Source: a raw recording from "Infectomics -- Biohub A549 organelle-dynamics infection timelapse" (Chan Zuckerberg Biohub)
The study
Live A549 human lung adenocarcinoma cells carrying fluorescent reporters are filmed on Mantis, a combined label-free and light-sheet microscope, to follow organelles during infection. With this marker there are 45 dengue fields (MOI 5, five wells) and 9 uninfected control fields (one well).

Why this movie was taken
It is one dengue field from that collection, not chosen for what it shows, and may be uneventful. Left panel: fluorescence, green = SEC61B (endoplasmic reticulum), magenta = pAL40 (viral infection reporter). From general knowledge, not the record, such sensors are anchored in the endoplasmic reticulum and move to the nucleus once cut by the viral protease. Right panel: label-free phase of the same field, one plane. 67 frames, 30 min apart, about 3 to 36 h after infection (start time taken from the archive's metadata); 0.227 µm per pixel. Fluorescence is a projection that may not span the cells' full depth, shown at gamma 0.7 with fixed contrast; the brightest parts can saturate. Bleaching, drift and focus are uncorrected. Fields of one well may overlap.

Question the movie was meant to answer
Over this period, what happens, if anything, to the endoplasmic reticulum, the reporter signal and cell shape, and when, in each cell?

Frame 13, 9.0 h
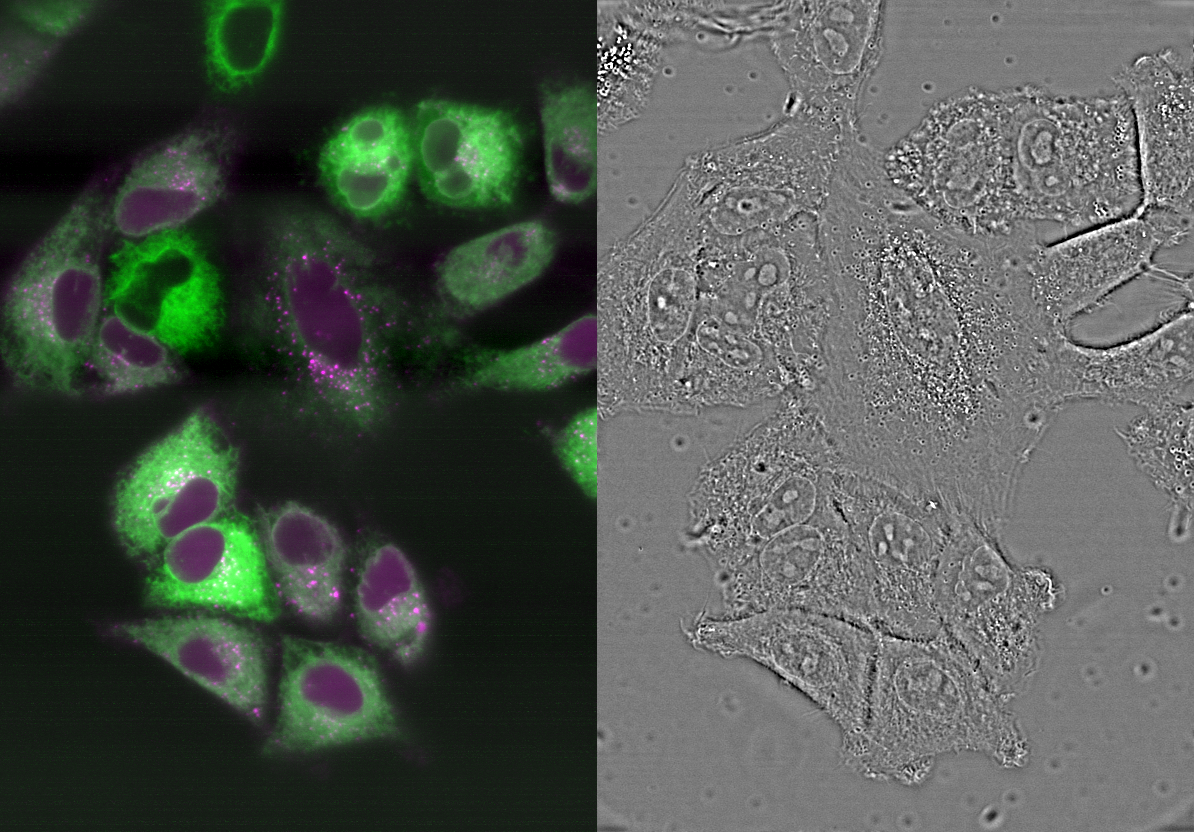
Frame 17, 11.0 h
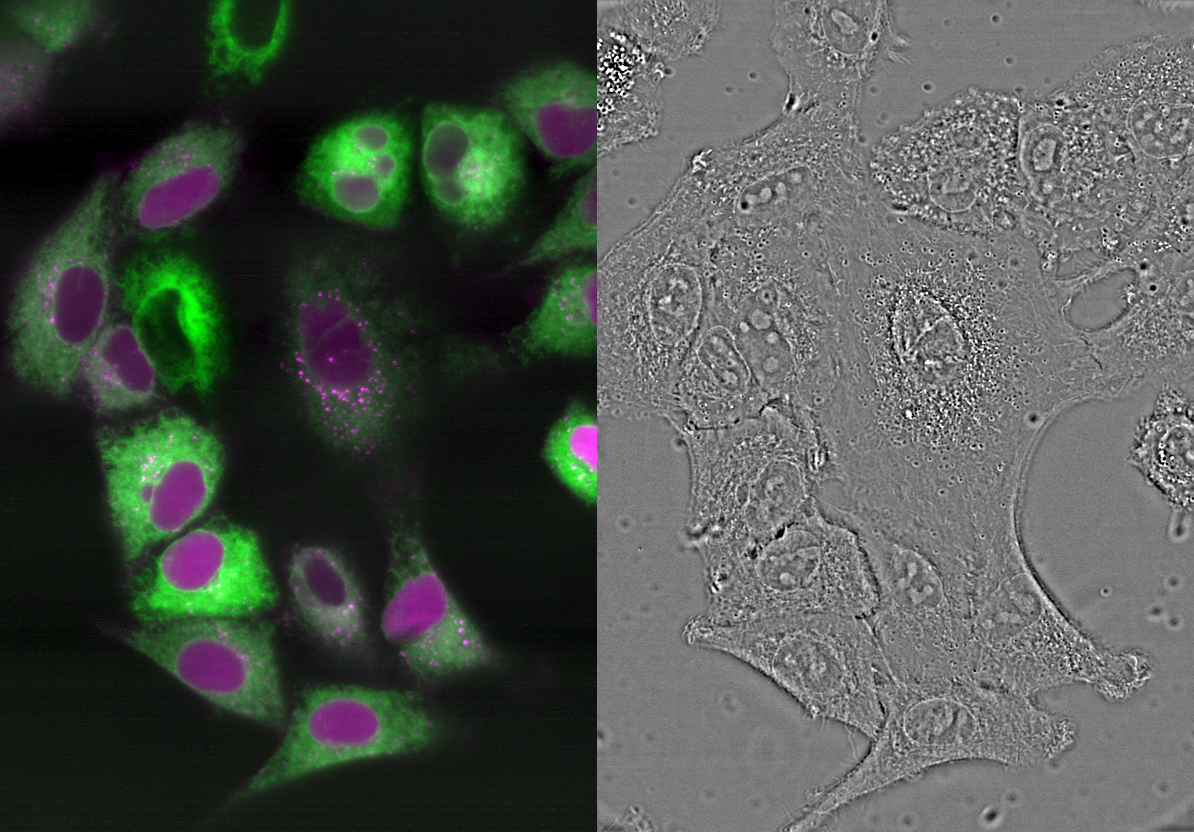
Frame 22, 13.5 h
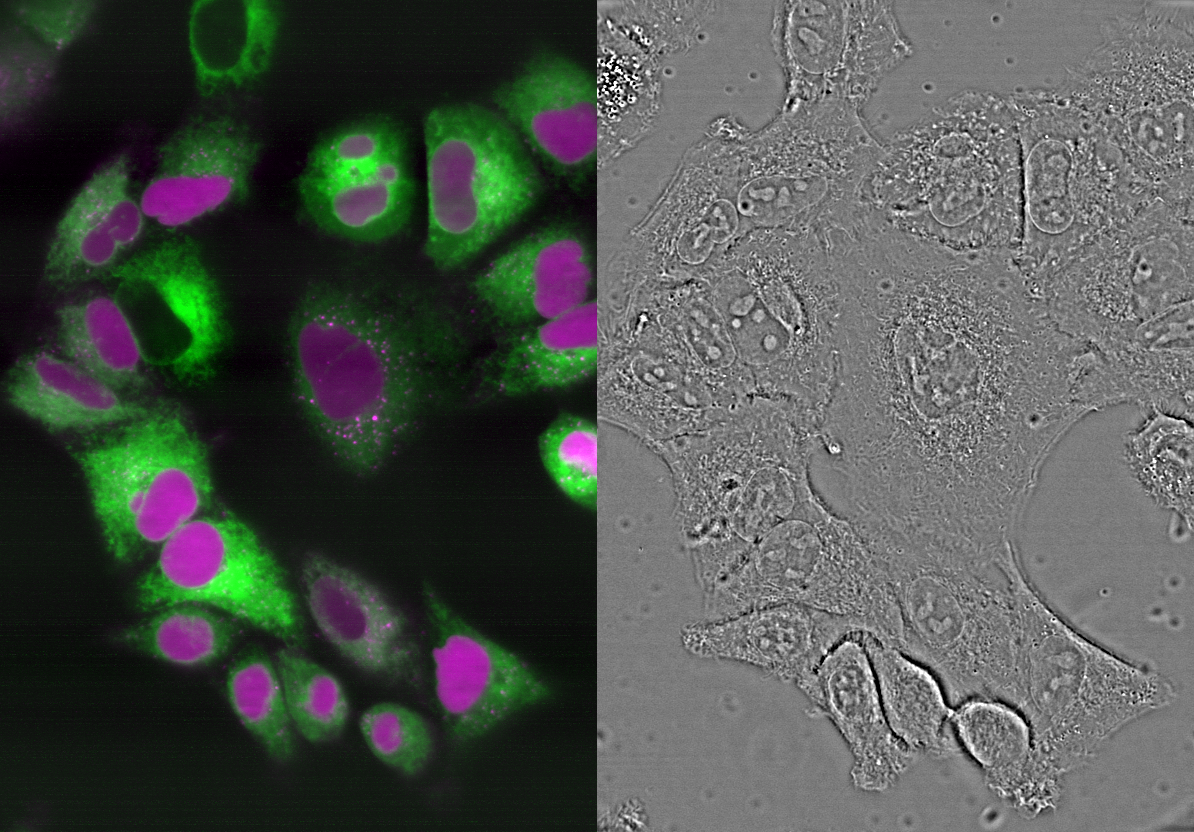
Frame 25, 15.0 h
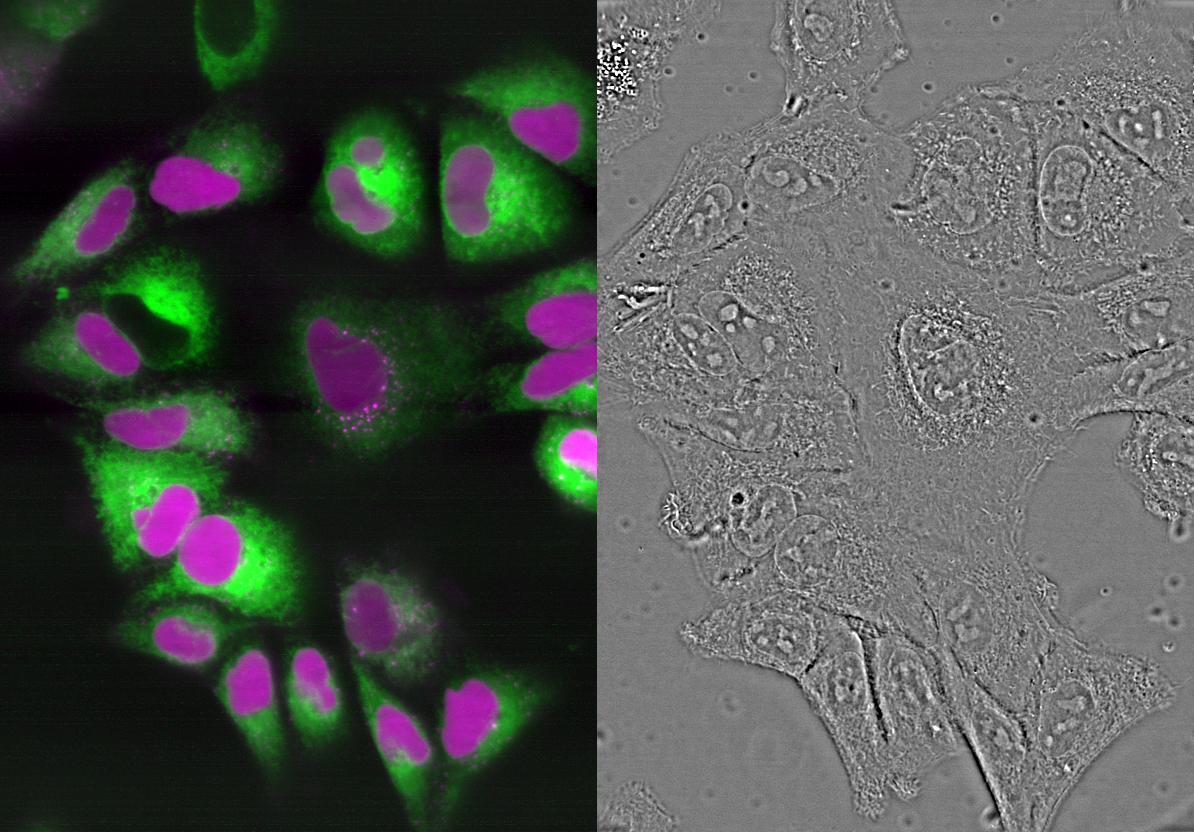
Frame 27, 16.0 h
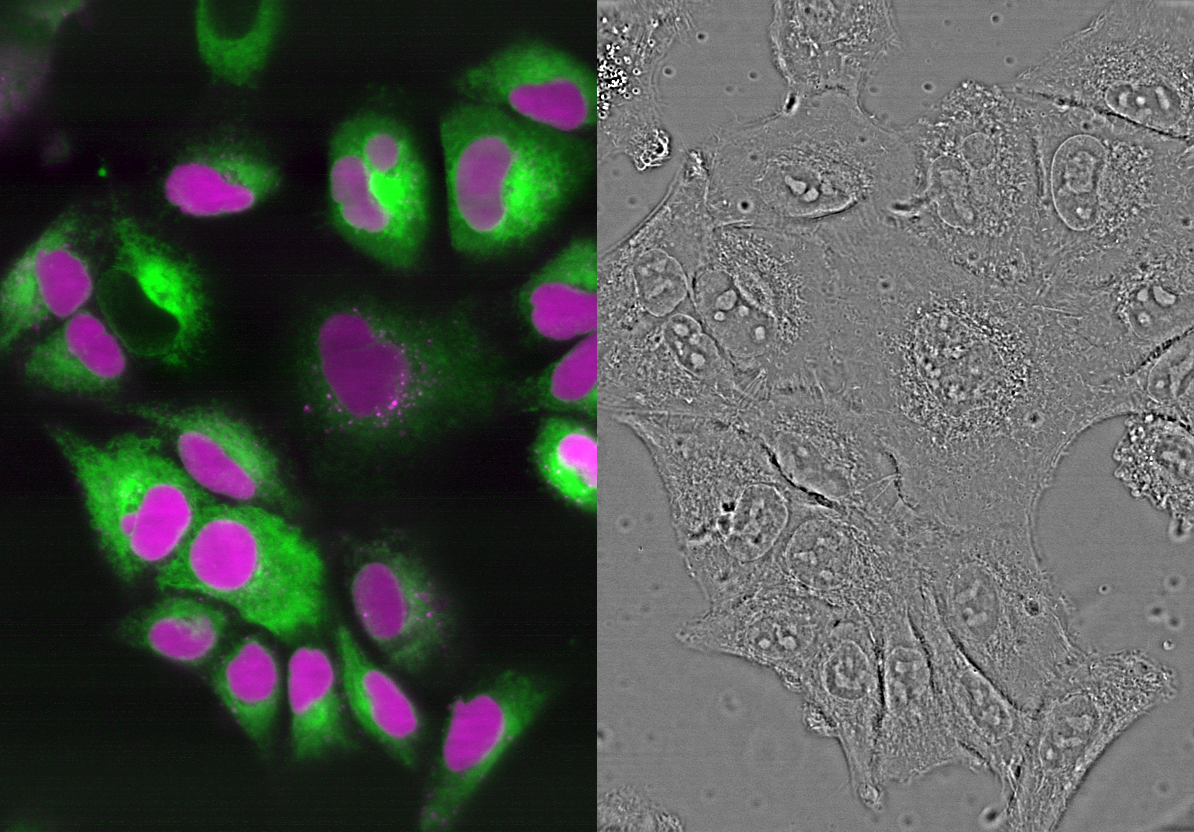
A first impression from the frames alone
The earliest reporter-positive cell slowly loses nuclear reporter and keeps a normal-looking ER. Seen: this cell is the first whose reporter rises (about 7.5 h) and is bright at 16-18 h. Without dividing, its nucleus then dims through about 21-24 h and is one of the dimmest reporter-positive nuclei at 30-36 h, while touching neighbours stay near saturation. Its dense ER had loosened by 16 h, and it shows no compact ER mass or crowded vacuoles later. Its partner instead divides, and the daughters develop very bright nuclei, dense ER, blebbing and, in one, vacuoles. The notes do not describe this fall. Inference: protease output may have dropped, as in a controlled or abortive infection, with cut sensor then turning over. Alternatives are nuclear flattening, growth dilution, reduced sensor synthesis, or bleaching that saturation hides in the brighter neighbours. Milder dimming in the upper-left cell and the small lower cell supports a general contribution.

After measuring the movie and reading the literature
Dengue reporter fades as sensor supply runs out
One dengue-infected cell loses about 70% of its nuclear infection-reporter signal between 16.5 and 36 h, as do about a quarter of tracked cells (13 of 56 lose at least half after 20 h), and because uncut sensor does not build up again in that cell the fade is more likely a loss of sensor supply than proof that infection switched off.

The first reader saw an early reporter-positive cell lose nuclear reporter and suggested reduced protease output. The fall is real; the movie does not support that reading, though it cannot exclude it. The needed tests (NS3 staining, labelling of new protein, sensor half-life) cannot be run here.

Seen. On a linear scale the nucleus peaks at 0.73 at 16.5 h and declines to 0.22 at 36 h, never saturated, with projected area not growing, and a half-life near 12 h. An unsaturated neighbour holds its signal. The cell rises early (8-8.5 h), but a right-edge cell is brighter by 10.5-11 h.

If protease faded while sensor was still made, uncut sensor should return to the ER. In the target it goes from 0.20 at 10 h to 0.014 at 34 h, and whole-cell reporter turns from gain to loss at 16 h. Across 56 tracked cells, 13 fall to half or less after 20 h, and 12 of those 13 show no appreciable return of uncut sensor.

Against my reading: cells that keep at least 90% are equally depleted at 20 h and, at 36 h, slightly more so. Depletion is thus general and does not decide which cells fade. Fading goes with loss of SEC61B (rho 0.57; 13 of 13 fallers, but also 5 of 16 holders) and with large nuclei (rho -0.62). The first fits lower synthesis; both fit flatter cells. Integrated nuclear signal falls below 0.9 in 41 of 56 cells, so a general loss, including bleaching, contributes.

Could the data handling produce it? Display saturation could not for this nucleus. The projection's type and depth are unknown: a cell thinning or leaving the collected depth could dim without biological loss, and I could not measure height. Bleaching is uncorrected. Pixel scaling and gamma were inverted only approximately.

The ER is not simply normal: a saturated juxtanuclear SEC61B mass disappears between 15.5 and 16.0 h (862 to 0 saturated pixels), just before the peak. This is one cell, and the texture score did not generalise.

Inferred. Loss of sensor supply followed by decay is the best account (about 0.6). Dengue-induced repression of host translation, known in A549 (PMC5225315), is a plausible but untested cause. The nearest sensor study, PMC9640912, filmed 20 h and saw continued increase; the later decline is what remains to report. Practical lesson, for these four fields: a dim late nucleus should not be read by itself as a controlled infection.

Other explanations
1. Protease output dropped (controlled or abortive infection). About 0.1. For: real fall; the cell does not round or vacuolate. Against: with continuing synthesis, uncut sensor should return; in the target it does not. If synthesis also stopped, a protease drop would be invisible here. Needs NS3/dsRNA staining, not available.
2. Thickness or flattening, spreading the product or moving it out of the collected depth. About 0.15. For: larger nuclei at 20 h fall more (rho -0.62 in 47 never-saturated cells; -0.51 in 45 cells away from the edge), and SEC61B dims in parallel. Against: the target's projected area does not grow after its peak, and integrated signal across all cells still declines (median 0.57; 13 of 13 fallers 0.5 or less). Height was not measured, and the integral excludes height changes only if the projection sums depth.
3. Bleaching as sole cause. About 0.1. For: identical exposure; 41 of 56 integrated nuclear signals are below 0.9, so loss is general; uninfected foreground falls about 13% from 21 to 36 h, with synthesis masking bleaching. Against: 16 of 56 keep at least 90% of intensity, including the unsaturated neighbour, whose integrated ratio is 1.23. Those could have ongoing synthesis, so a large bleaching contribution is not excluded.
4. Saturation, stripe or segmentation error. About 0.02: no saturation, even background along the target's rows.
5. Early risers fall more: not supported, rho -0.15, p = 0.43, n = 31.

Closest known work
Nearest: PMC9640912 (opened), FlavER, an ER-anchored NLS reporter cut by dengue protease, filmed in U2OS. Same: sensor type, start at about 8 h. Differs: linear nuclear increase over a 20 h imaging period and rising ER signal; the passages read report no later decline. Left as new: only that, in 36 h recordings, 13 of 56 nuclei then lose at least half their signal while uncut sensor stays depleted.
PMC5225315 (opened): dengue represses host translation, polysomes in Huh7 and A549, single-cell puromycin in Huh7. Supplies a likely mechanism; fixed or bulk assays, no sensor.
PMC4697809 (opened): live single-cell dengue and interferon reporters in A549, heterogeneous; bears on the controlled-infection rival; the passages read show no protease-sensor decline.
PMC5697845 (abstract only): NS3-dependent Cre sensor, no turnover kinetics.
PMC8177694 (abstract only): RNase L arrests mRNA export heterogeneously, dengue included; a possible route to lost sensor synthesis, untested here.

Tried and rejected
Saturation: none in target. Nuclear spreading: projected area does not grow. Bleaching as sole cause: disfavoured, not excluded as a large contributor. Early onset predicts fall: no. Level at 20 h: rho -0.19, p = 0.21. ER texture, compactness, rim contrast, nuclear/cytoplasmic green: none significant; cytoplasmic green at 21-30 h weakly associated with holding (rho 0.37, p = 0.005), nuclear area more strongly (rho -0.49); several features were tried, so these are exploratory. Depth of sensor depletion as what separates fallers from holders: rejected (20 h p = 0.44; 36 h difference small and in the opposite direction). Early nuclear segmentation was unreliable, so early times use hand-placed discs.

